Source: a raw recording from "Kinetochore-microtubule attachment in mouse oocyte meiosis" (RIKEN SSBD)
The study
The authors ask how the stability of kinetochore-microtubule attachments is regulated in space and time during meiosis I in mouse oocytes, including the role of Aurora B and C kinases.

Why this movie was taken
It is one of a set of live recordings following kinetochores and chromosomes in oocytes, in an experiment with the Aurora B/C inhibitor AZD1152. The archive says the drug was added 3 h after nuclear envelope breakdown. The frame of addition is not recorded, and the set may include untreated controls, so treatment of this oocyte is not certain. It is one of two recordings in its session, probably consecutive parts; the stage at the first frame is not recorded. Left: confocal fluorescence, maximum projection of 17 planes 1.5 µm apart; green, mEGFP-CENP-C (kinetochores); magenta, H2B-mCherry (chromosomes). Right: transmitted light, middle plane only. Field 30 µm, 0.119 µm per pixel; 147 frames about 5.14 min apart, 0 to 751 min. 27 frames are missing and black. Whole-field jumps are probably microscope re-centring. Images are smoothed, with fixed contrast per channel; bleaching is uncorrected. The projection hides depth, and microtubules are not labelled. The recording was not chosen for what it shows and may be uneventful.

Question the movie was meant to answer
How do the arrangement and movement of chromosomes and kinetochores change, if at all, over the recording?

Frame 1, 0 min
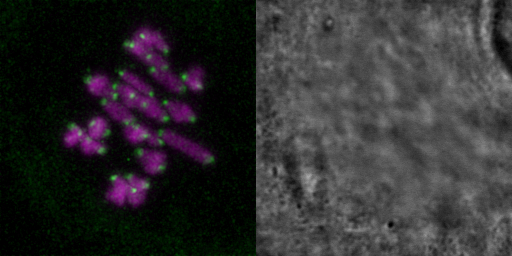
This mouse oocyte is in meiosis I and appears to be in prometaphase I, with its bivalents condensed and partly aligned but not yet gathered into a tight plate. A mouse oocyte normally has 20 bivalents, each a pair of homologues held together by crossovers and arm cohesion. Mouse centromeres lie near chromosome ends, so the kinetochores, marked by CENP-C, cap the bivalents. On the acentrosomal spindle, sister kinetochores normally act together and the two homologues attach to opposite poles. In other work, stable attachments build up slowly over hours, while Aurora B/C destabilizes incorrect ones; inhibiting these kinases tests how that control shapes alignment and segregation.

Several central H2B-labelled bivalents are already elongated, lie roughly parallel and carry CENP-C spots at opposite ends, suggesting that microtubule forces are pulling homologues apart along a shared axis, although the microtubules are unseen. Others form compact clusters at the edges of the array; they may be unaligned, tilted toward the viewer or simply overlapping in projection. No separated homologue sets are visible, so anaphase I has not begun. In transmitted light, the smooth cytoplasm around the chromosomes, with granules beyond it, fits an organelle-poor spindle region. A single frame cannot show whether AZD1152 is present.

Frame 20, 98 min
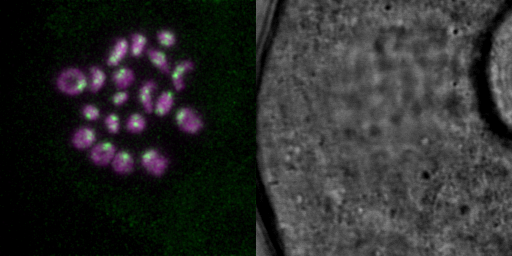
The bivalents spread into a looser array over the first hour, then the whole array probably turned until one spindle pole faced the viewer. About 19 separate H2B-labelled bodies, close to the 20 expected bivalents, now form a rounded rosette. Larger ones lie mostly toward the rim and small ones nearer the centre, as in metaphase plates seen from a pole in other cells.

Until 67 min, many bivalents kept parallel long axes with CENP-C at opposite ends, fitting continued stretch between opposing attachments. By 98 min, most look short and their CENP-C spots lie over the chromatin. A plate viewed end-on would foreshorten them all together. Lost tension or altered attachment could also shorten them, and a polar view makes early homologue separation hard to exclude.

The edge cluster noted at the start has resolved into single bivalents, so it was neighbours lying close or overlapping. Nothing here reveals whether AZD1152 is present.

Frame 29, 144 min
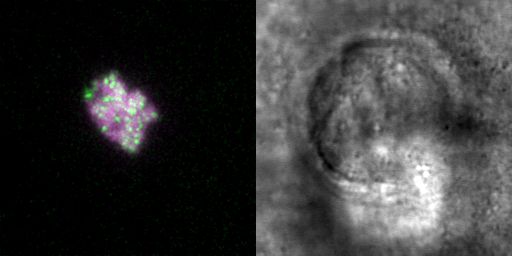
The oocyte probably leaves metaphase I between 123 and 139 min: its bivalents turn back to a side view under tension, and then all the chromatin in view is compacted into one mass. By 113 min, elongated bivalents again carry CENP-C at opposite ends, which supports foreshortening as the reason they looked short at 98 min. They pack closer by 123 min, but one stays beyond the array with its CENP-C mostly on the side facing it, so it may be unattached or held by one pole only.

From 139 to 144 min the mass, about 10 µm long and studded with CENP-C, lies within a curved outline about 18 µm wide. Diffuse cytoplasmic CENP-C around it has fallen to roughly a fifth, as it does around polar-body chromatin in another oocyte of the session, so the chromosomes are probably in a forming cortical protrusion. Their H2B signal is still about 70% of the earlier value, which argues against half having left. The bright round body beside them was already there at 0 min and is probably an injected oil droplet, not a polar body. That other oocyte divides about 150 min later; such an early exit with an unaligned bivalent would fit weakened checkpoint control, though mouse oocytes also tolerate some misalignment (PMC3220673).

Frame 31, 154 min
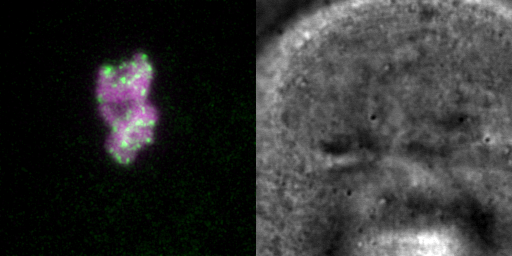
The oocyte's chromatin now appears as two joined lobes, most likely the same mass turned side-on rather than a mass splitting or a different chromosome set. Between 149 and 154 min it lengthens from about 8.5 to 13 µm, and its H2B signal rises by more than a third, to about 90% of the value before compaction. An elongated mass first seen end-on, with chromatin hidden in depth, would do this; one homologue set should carry nearer half. The transmitted-light surroundings change at the same time, so the cell has probably rolled or been re-centred, with the bright droplet still beside the chromosomes.

The chromatin lies in a broad, finely granular dome under a curved cell margin, and dark creases mark both sides of its base, as if a constriction were starting there. This supports a large cortical protrusion carrying the chromosomes. Two lobes could mean that homologues have begun to part, but CENP-C spots are spread through both and also cluster near their junction, whereas separating homologues normally lead with their kinetochores. Individual chromosomes cannot be resolved, so separation remains unproven.

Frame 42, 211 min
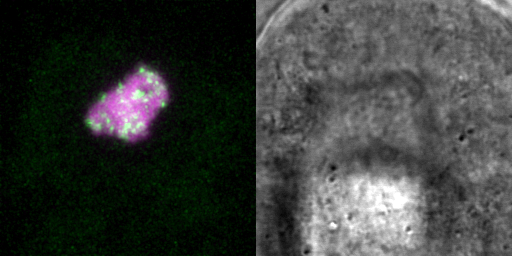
The oocyte pushes its chromosomes into an oversized polar-body-like protrusion and then probably draws it back, while the chromatin contracts into one mass. At 165 min a dome about 26 µm wide is pinched in from both sides at its base, and the chromatin reaches from the dome down into the neck. A nearly complete outline shows at 185–190 min, but the lower border is gone by 201–211 min. Diffuse CENP-C around the chromosomes more than doubles between 190 and 211 min, as expected if they return to the main cytoplasm. Refocusing alone explains that less well, so the furrow probably regressed without completing cytokinesis. In other work, mouse oocytes with Aurora B/C inhibited start to extrude polar bodies and then retract them (PMC3937256), so AZD1152 would fit here.

The waist between the chromatin lobes fills in by about 190 min and the mass shortens from roughly 13 to 11 µm, turning through a right angle by 211 min with CENP-C scattered throughout. H2B stays near its value before compaction, so both homologue sets have probably remained together. They may be collapsing on a short or disorganised spindle.

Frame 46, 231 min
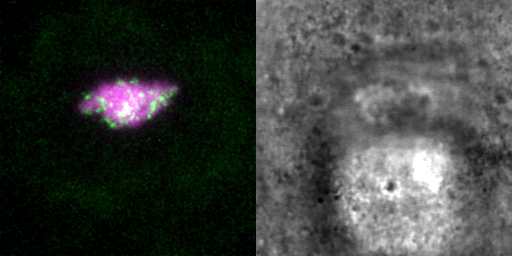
The oocyte's chromosomes stay together as one mass, but that mass turns and flattens. It swings by roughly a third of a right angle between 211 and 231 min, half of it before 216 min. After 216 min its short axis shrinks from about 7 to 6 µm while its length stays near 10–11 µm, leaving a lens with tapered ends. Spindle forces may be drawing the chromosomes into a plate now seen nearly edge-on, but a disc-shaped clump simply tilting would look much the same.

CENP-C spots sit at both tips and along the flank facing the bright droplet, with others over the middle and a few on the opposite edge. This is not the clear two-sided arrangement of a bioriented plate, and no second set separates. Granular cytoplasm now surrounds the mass on all sides and diffuse CENP-C around it stays as high as at 211 min, which supports its return from the protrusion into the main cell body, although the cell margin passes out of view. The flattening makes simple collapse into a clump less secure.

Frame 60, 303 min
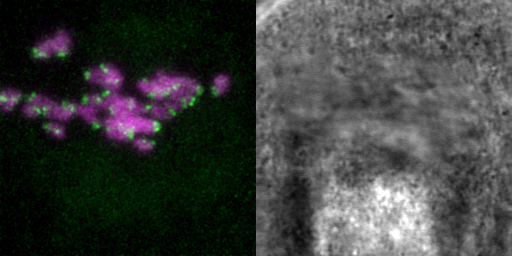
The oocyte's clumped chromosomes are coming apart and scattering, and no clean division into two sets is visible. By 257 min the mass is broadening and chromosome ends protrude; by 278 min several elongated bodies lie roughly parallel with CENP-C at their tips. Spread along that axis then speeds up, from about 16 to at least 27 µm by 303 min, when some chromatin reaches the field edge. Tilting alone cannot explain this, so the clumping was reversible, and the lens at 231 min was not a lasting plate.

Spindle forces are probably pulling individual chromosomes without holding them at an equator. Their total H2B is slightly above, not half, its value before the mass formed, so few or no chromosomes seem to have been lost to a polar body. Some small outliers show CENP-C at one end only, which would fit homologues separated but kept in one cell, now individualising on a second-division-like spindle. Overlap and depth could hide a second kinetochore, and disordered anaphase I is not excluded. A curved cell margin returns without a visible furrow. Cytokinesis failure leaving misaligned univalents is known when Aurora B/C is inhibited (PMC3937256), but treatment here is unproven.

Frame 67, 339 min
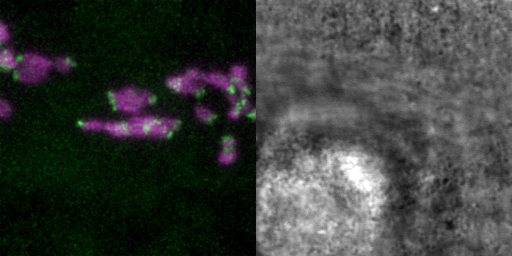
The oocyte's chromosomes keep being pulled apart along one axis, but incompletely: groups move outward on both flanks while several stay in the middle. The array in view lengthens from about 28 to at least 32 µm between 309 and 339 min, and its left end leaves the field, so re-centring is not the whole story. Spindle elongation, pole-directed pulling or both could drive it.

The stragglers look taut. The longest central strand spans about 12 µm, but CENP-C clusters along its middle as well as at its thin tip, so it is probably several chromosomes in a row rather than one stretched bivalent. A shorter body beside it carries CENP-C at both ends. Mouse sister kinetochores normally sit together at one end, so that body favours two homologues still joined and pulled both ways. The array therefore looks mixed: some homologues may have separated earlier, while others have not. It is unlike two sets in anaphase, because kinetochores do not lead consistently on the flanks, chromosomes remain in the middle and no furrow is visible. Faulty correction under AZD1152 would fit, but treatment remains uncertain.

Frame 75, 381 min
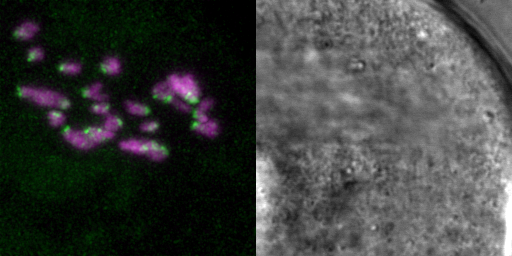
The oocyte's chromosomes stop moving apart and spread sideways instead, making a loose array rather than two sets. The outlying group beyond one flank stays in reach of the rest after 355 min. Total length falls from about 32 µm at 339 min to 26 µm at 381 min, while the array broadens from about 12 to 14 µm. Pulling to opposite poles therefore seems stalled. Parallel streaks in the smooth, granule-poor cytoplasm fit a broad spindle, though its microtubules are unlabelled.

The 12 µm strand comes apart into separate bodies by 355 min. A shorter body, about 6 µm long, keeps CENP-C at both ends through 381 min. Its H2B content stays nearly constant and matches that of a large bivalent, so at least one bivalent probably remains joined. Many small bodies carry CENP-C at one end, and some hold less of the H2B in view than the smallest bivalent did before the mass formed, so they are probably homologues already apart. This mixture suggests incomplete separation, with both kinds of chromosome in one cytoplasm. The visible cell margin shows no furrow.

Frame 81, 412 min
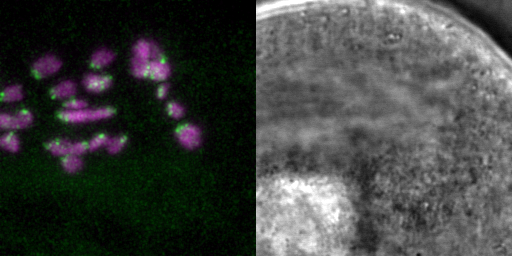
The oocyte's chromosomes keep rearranging within the array without resolving into two sets. Their single-ended bodies still point various ways: small ones toward the left mostly carry CENP-C on their outward side, whereas one compact body at the opposite flank keeps CENP-C on the side facing the array from 391 through 412 min. That orientation does not fit a homologue led poleward by its kinetochore. It is more likely unattached, or held from the array side with its arms trailing outward. Elongated bodies with CENP-C at both ends persist, one about 7 µm long at 412 min and parallel to the transmitted-light streaks, so some bivalents probably remain joined and stretched, although overlap could mimic this.

The bright, granular-looking round body advances about 7 µm between 396 and 412 min while the outlying chromosome barely shifts. It resembles the rounded inclusion present since the start, probably an injected oil droplet, so it is most likely moving with the surrounding cytoplasm or as the oocyte rolls. Re-centring alone cannot explain that. Some chromosomes probably lie outside the field, so total spread cannot be judged, and the visible margin shows no furrow.

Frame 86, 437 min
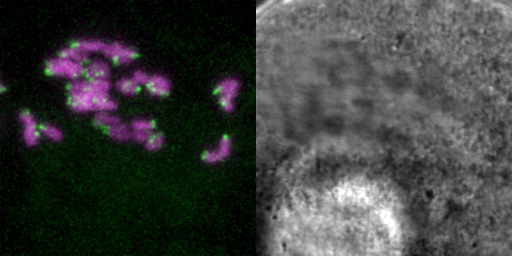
The oocyte's chromosomes first string out further along the presumed spindle axis, then most gather into a broad cluster with stragglers on either side, so segregation still does not proceed. A central body with CENP-C at both ends lengthens from about 7 to 8 µm between 412 and 417 min, while the compact outlier draws some 4 µm farther from it. By 422–427 min many bodies lie in rows along the transmitted-light streaks, fitting pulling along spindle fibres.

By 432 min a dense group is in view, and by 437 min it forms a curved assembly whose upper body is bowed. Re-centring probably brought in some of it, and fading streaks suggest the spindle tilted or left focus, so true regrouping is only likely. Tilt alone fits poorly, because chromosomes still span about 28 µm. A bent outlier keeps CENP-C at both ends, probably an intact, misaligned bivalent. This favours persistent failure to align over orderly anaphase I; AZD1152 could contribute.

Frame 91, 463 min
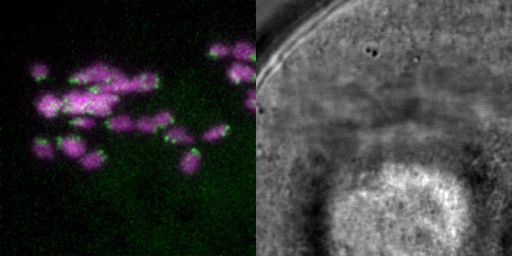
The oocyte's chromosomes are sorting unevenly along the spindle axis, still without forming two clean sets. From 453 min the outliers on the side nearer the cell margin close up against the dense group, now drawn into rows along the streaks, while the pair beyond its other end recedes from about 4 to 10 µm. Different fates at the two ends rule out re-centring alone. One small body near the granular dome appears to slide about 10 µm past its neighbours between 448 and 463 min, with CENP-C mainly on its leading side; this fits a chromosome pulled toward one pole by a single kinetochore attachment.

The dome also shifts about 6 µm relative to the dense group over those 15 min, as the cell margin comes within roughly 5 µm of the nearest chromosomes. Spindle migration toward the cortex or cell rolling could contribute. Chromosomes still bridge the middle and no furrow is visible, so partial, disordered segregation is possible but coordinated anaphase I remains unsupported.

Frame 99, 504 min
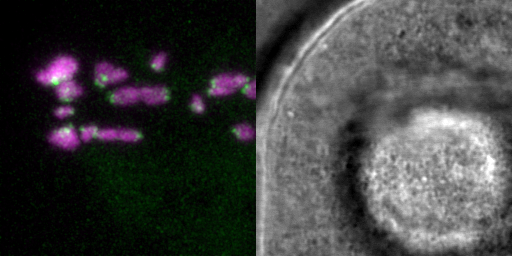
The oocyte's chromosomes are sorting into three zones along the presumed spindle axis: a group near the cell margin, taut bodies in the middle and a third set partly beyond the field. The rowed dense group contracts into a clump by 484 min. A gap of about 4 µm then opens between it and a central body, mostly from 484 to 499 min, too uneven a change for re-centring.

Central bodies about 6–7 µm long repeatedly carry CENP-C at both ends, and their H2B content is close to that of a large bivalent. Some homologues are therefore probably still joined and bioriented, though end-to-end overlap remains possible. The margin-side chromosomes stand in a column across the axis, as at a broad spindle pole. However, many of their CENP-C spots face inward or sideways, so they could be separated homologues or bivalents attached to one pole. Uncorrected attachments under AZD1152 would fit; no furrow is visible.

The bright dome now appears as a complete rounded body about 17 µm across. It resembles the inclusion seen beside the chromosomes since the start, so it is probably an oil droplet left by injection rather than a polar body.

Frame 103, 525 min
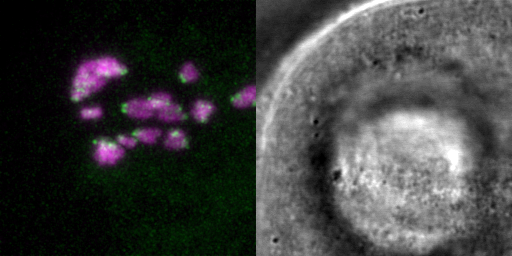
The oocyte's chromosomes clump at the margin side and drift back toward the middle, so the three-zone sorting I described at 504 min is not lasting. Three separate upper bodies touch by 509 min, form one compact mass by 520 min, and open into a crescent about 7 µm long. This mass now overlaps the central chromosomes along the axis, closing the earlier gap there.

One central body about 6–7 µm long keeps CENP-C at both ends until other chromatin overlies it, probably a bivalent still under tension. The thin lower body appears as two by 509 min, with a gap by 525 min. Their CENP-C spots lie mainly on outer sides, which could mean homologues parting, or simply two chromosomes lined up end to end.

The nearest chromosomes recede from about 1 to 4 µm from the cell margin while the rounded inclusion approaches it, so re-centring alone is insufficient; cell rolling or spindle movement could contribute. No furrow appears, and unstable positioning still fits poorly with coordinated anaphase I.

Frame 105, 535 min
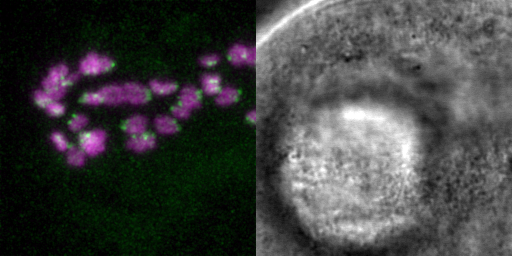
The oocyte's margin-side clump breaks up again, so that contact was temporary rather than a set of chromosomes gathered at a pole. The crescent opens mostly by 530 min, and by 535 min the array is a loose scatter of about 20 H2B-labelled bodies spanning at least 26 µm. That count cannot separate bivalents from single homologues, because some chromosomes overlap or lie beyond the field.

A central body about 8 µm long still ends in CENP-C on both sides, but a small body touching it at 530 min may now overlap it, so it need not be one stretched bivalent. The lower pair with outward-facing CENP-C stays about 3.5–4 µm apart, giving no support for homologues actively parting. A large upper body carries CENP-C on its inward end, again unlike orderly anaphase.

The rounded body shifts about 6 µm but the lower clump only about 2 µm, so re-centring alone cannot explain the motion. Cell rolling or continued, unstable spindle pulling probably contributes.

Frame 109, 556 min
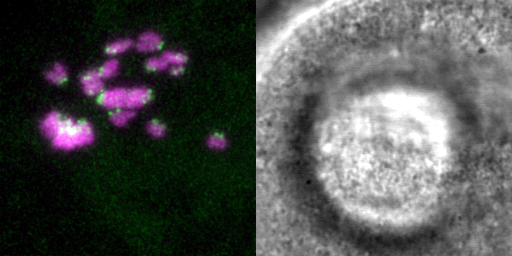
The oocyte's chromosomes gather unevenly again: one end of the array builds a dense clump while the rest stay scattered, so segregation still lacks two matching sets. The few bodies near that end at 535 min are partly joined by 545 min and form a bright mass about 6 µm wide by 556 min. Its CENP-C spots gather over the middle and inner flank, with chromatin projecting outward, perhaps because kinetochores are drawn toward a shared pole; simple overlap is possible.

The 8 µm central body shows separate lobes at 545 min, supporting overlap of neighbours. A thick body about 6.5 µm long at 556 min still carries CENP-C at both ends, but it too may be two chromosomes.

Fewer than 15 bodies are now distinguishable. Clumping and movement beyond the field probably explain this. Between 545 and 556 min the rounded body moves about 4.6 µm but the clump only about 2.5 µm, so they are not rigidly linked. No furrow appears.

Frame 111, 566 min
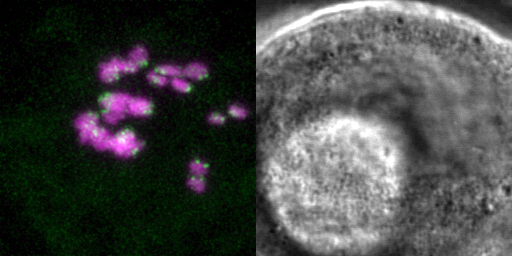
The oocyte's chromosomes still cannot hold a position: the dense clump unfolds and is drawn back toward the middle. It opens mostly by 561 min into a crescent about 8–9 µm long, with CENP-C still mainly on its inner side. Its distance from the thick central body falls from about 8 to 4 µm. As at 525 min, this fits kinetochores pulled by unstable attachments rather than homologues delivered to a pole.

At the opposite end, two bodies about 7 µm apart appear to close to 2 µm, stacking with CENP-C on corresponding sides. Two small bodies with CENP-C come into view nearby, probably from outside the field, so the array's full extent remains uncertain. Another row resolves into about four bodies, so end-to-end neighbours can mimic stretched bivalents.

The rounded body moves about 6 µm while the clump travels nearly 5 µm the other way, ruling out re-centring alone. The clump passes across the body's outline, so it probably lies at another depth rather than carrying these chromosomes. No furrow appears.

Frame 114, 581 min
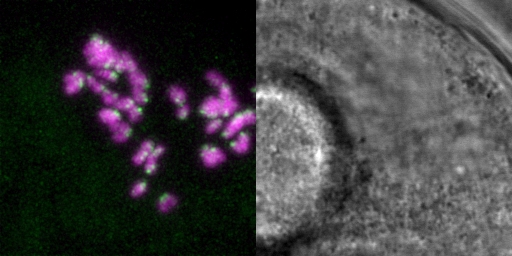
The oocyte's chromosomes redistribute into two unequal groups bridged by stragglers, and some homologues have probably separated. By 571 min the thick central chromatin lies against its neighbours as two dense clumps. By 581 min narrower strands loop around a chromatin-free space, so this clumping is again temporary.

A second dense group now reaches the field edge, about 6 µm from the loop. Much of it probably lay outside the view, so the falling count at 556 min was partly missing chromosomes. Roughly 25 chromatin lobes are now visible, more than the 20 bivalents expected. That favours partial homologue separation, although one bivalent can show two lobes.

The groups resemble anaphase only loosely: CENP-C faces the gap on several chromosomes in both, whereas poleward homologues should lead with it. This still fits unstable, poorly coordinated attachments. The rounded body moves about 9 µm while the loop's group stays within roughly 2 µm, so rolling or spindle movement probably contributes. No furrow appears.

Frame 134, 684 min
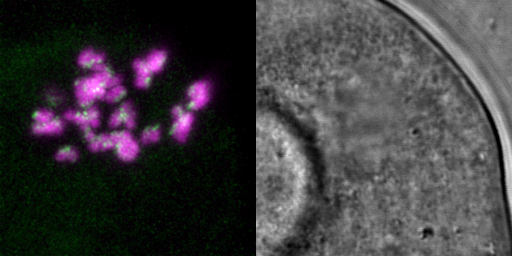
The oocyte's chromosomes keep cycling between gathering and being strung out for another 100 min, so the two groups seen at 581 min did not mature into anaphase sets. By 597 min much of the chromatin forms a curved chain with CENP-C mainly on its concave side, as if kinetochores faced a shared, pole-like focus. An open arrangement follows at 617 min. Then, at 633 and again at 669 min, bodies stretch into roughly parallel rows spanning about 26–28 µm, which fits renewed pulling along spindle fibres.

By 684 min the array has shortened to about 21 µm and drawn into clumps, several with CENP-C near their centres. Relaxed tension or a spindle tilted toward the viewer could both explain this. Three small bodies at 669 min, mostly with CENP-C toward one end, support some separated homologues, but widely spaced views prevent tracking them. Outer chromosomes come within about 2 µm of the cell margin in projection, yet no furrow appears. Attachments that form but never settle still fit best; whether AZD1152 is responsible remains unproven.

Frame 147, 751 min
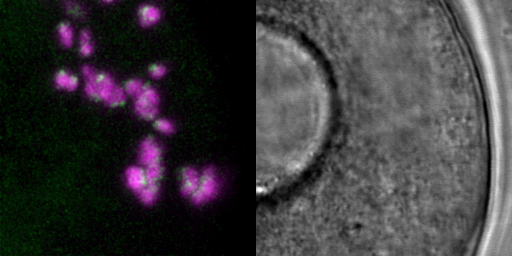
The oocyte's chromosomes remain unsettled to the end, and their long axis probably turns within the cell. From about 22 µm at 684 min, the array extends to roughly 33 µm by 720 min, narrows into a chain, and swings about 60° between 705 and 741 min, while the rounded inclusion still faces the nearest margin. Pulling along a long spindle that is itself rotating fits; sequential rearrangement, or chromosomes leaving the field, could mimic this.

Several small bodies at one end, spread around a chromatin-free space at 730 min, gather into two clumps by 751 min. CENP-C marks facing or inner parts of these clumps, again suggesting kinetochores drawn toward a local focus, or a small ring of chromosomes with their arms pointing outward. The other chromosomes form an uneven trail with one body bridging the gap, and some reach beyond the field.

Repeated stretching and clumping without two matching sets or a furrow supports persistent failure to hold an equator, with some homologues probably separated but kept in one cell. AZD1152 could explain it, but treatment remains unconfirmed.

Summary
In meiosis I, spindle microtubules pull homologues of each bivalent toward opposite poles through kinetochores, marked here by CENP-C. Aurora B/C normally helps release faulty attachments. At 0 min this oocyte's bivalents were partly aligned, many with CENP-C at opposite ends. They spread, turned into polar view at 98 min, and stretched again by 113 min with one left outside the array. By 139 min they had compacted into one mass, which lay in a broad protrusion, pinched on both sides at 165 min, whose border was lost by 201–211 min. By 303 min the mass had scattered into individual chromosomes, which strung out and clumped until 751 min without a lasting plate.

The most likely account is a failed first division: the oocyte left metaphase, began an oversized polar body, then took it back with nearly all its chromosomes. H2B stayed near its earlier level instead of halving. Later, some isolated bodies held only 1–2.5% of the H2B in view, less than the smallest bivalent before (nearly 3%), so some homologues had probably separated. Others probably stayed joined, because bivalent-sized bodies kept CENP-C at both ends.

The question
Largely answered. Arrangement changed from a partly aligned array (0 min), through a compact mass (139–231 min, clearest at 231), to unstable scattering (303–751 min; see 437, 535 and 751). Kinetochores changed from mostly capping elongated bivalents to mixed positions: one end, both ends, inward-facing or central. Spread of 26–33 µm cannot come from tilt alone. No division into two matching sets was seen. Retracted polar bodies and misaligned univalents are known when Aurora B/C is inhibited (PMC3937256), and another oocyte of the session divided normally at about 288 min, so this behaviour fits AZD1152. The movie does not prove it: treatment of both oocytes is unrecorded, microtubules are unlabelled, and 129–134 min is missing.

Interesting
First, the protrusion formed around all the visible chromatin and then disappeared. Diffuse CENP-C near the chromosomes fell to about a fifth, then recovered by 211 min. I am fairly sure of the protrusion and moderately sure it regressed. A membrane label in wide, deep stacks, in treated and control oocytes, would settle it.

Second, several clumps, including those at 525–566 and 751 min, carried CENP-C on inner or facing sides. Kinetochores may gather at local, perhaps extra, microtubule foci. However, the normally dividing oocyte later showed a ring of chromosomes with kinetochores inward and arms outward, so a partial equatorial ring is a plain alternative. Labelling microtubules and pole proteins would separate these.

Third, single-ended small bodies and two-ended large ones seem to share one cytoplasm, as if cohesion was lost on only some bivalents. Overlap could mimic part of this. Chromosome spreads at about 500 min, counting bivalents and univalents, would test it. The rounded body, about 17 µm wide, which moved about 10 µm between 566 and 581 min, is probably not a polar body: it was there from the start, and similar bodies lie in the other oocytes of the session, so an injected oil droplet is my best guess.

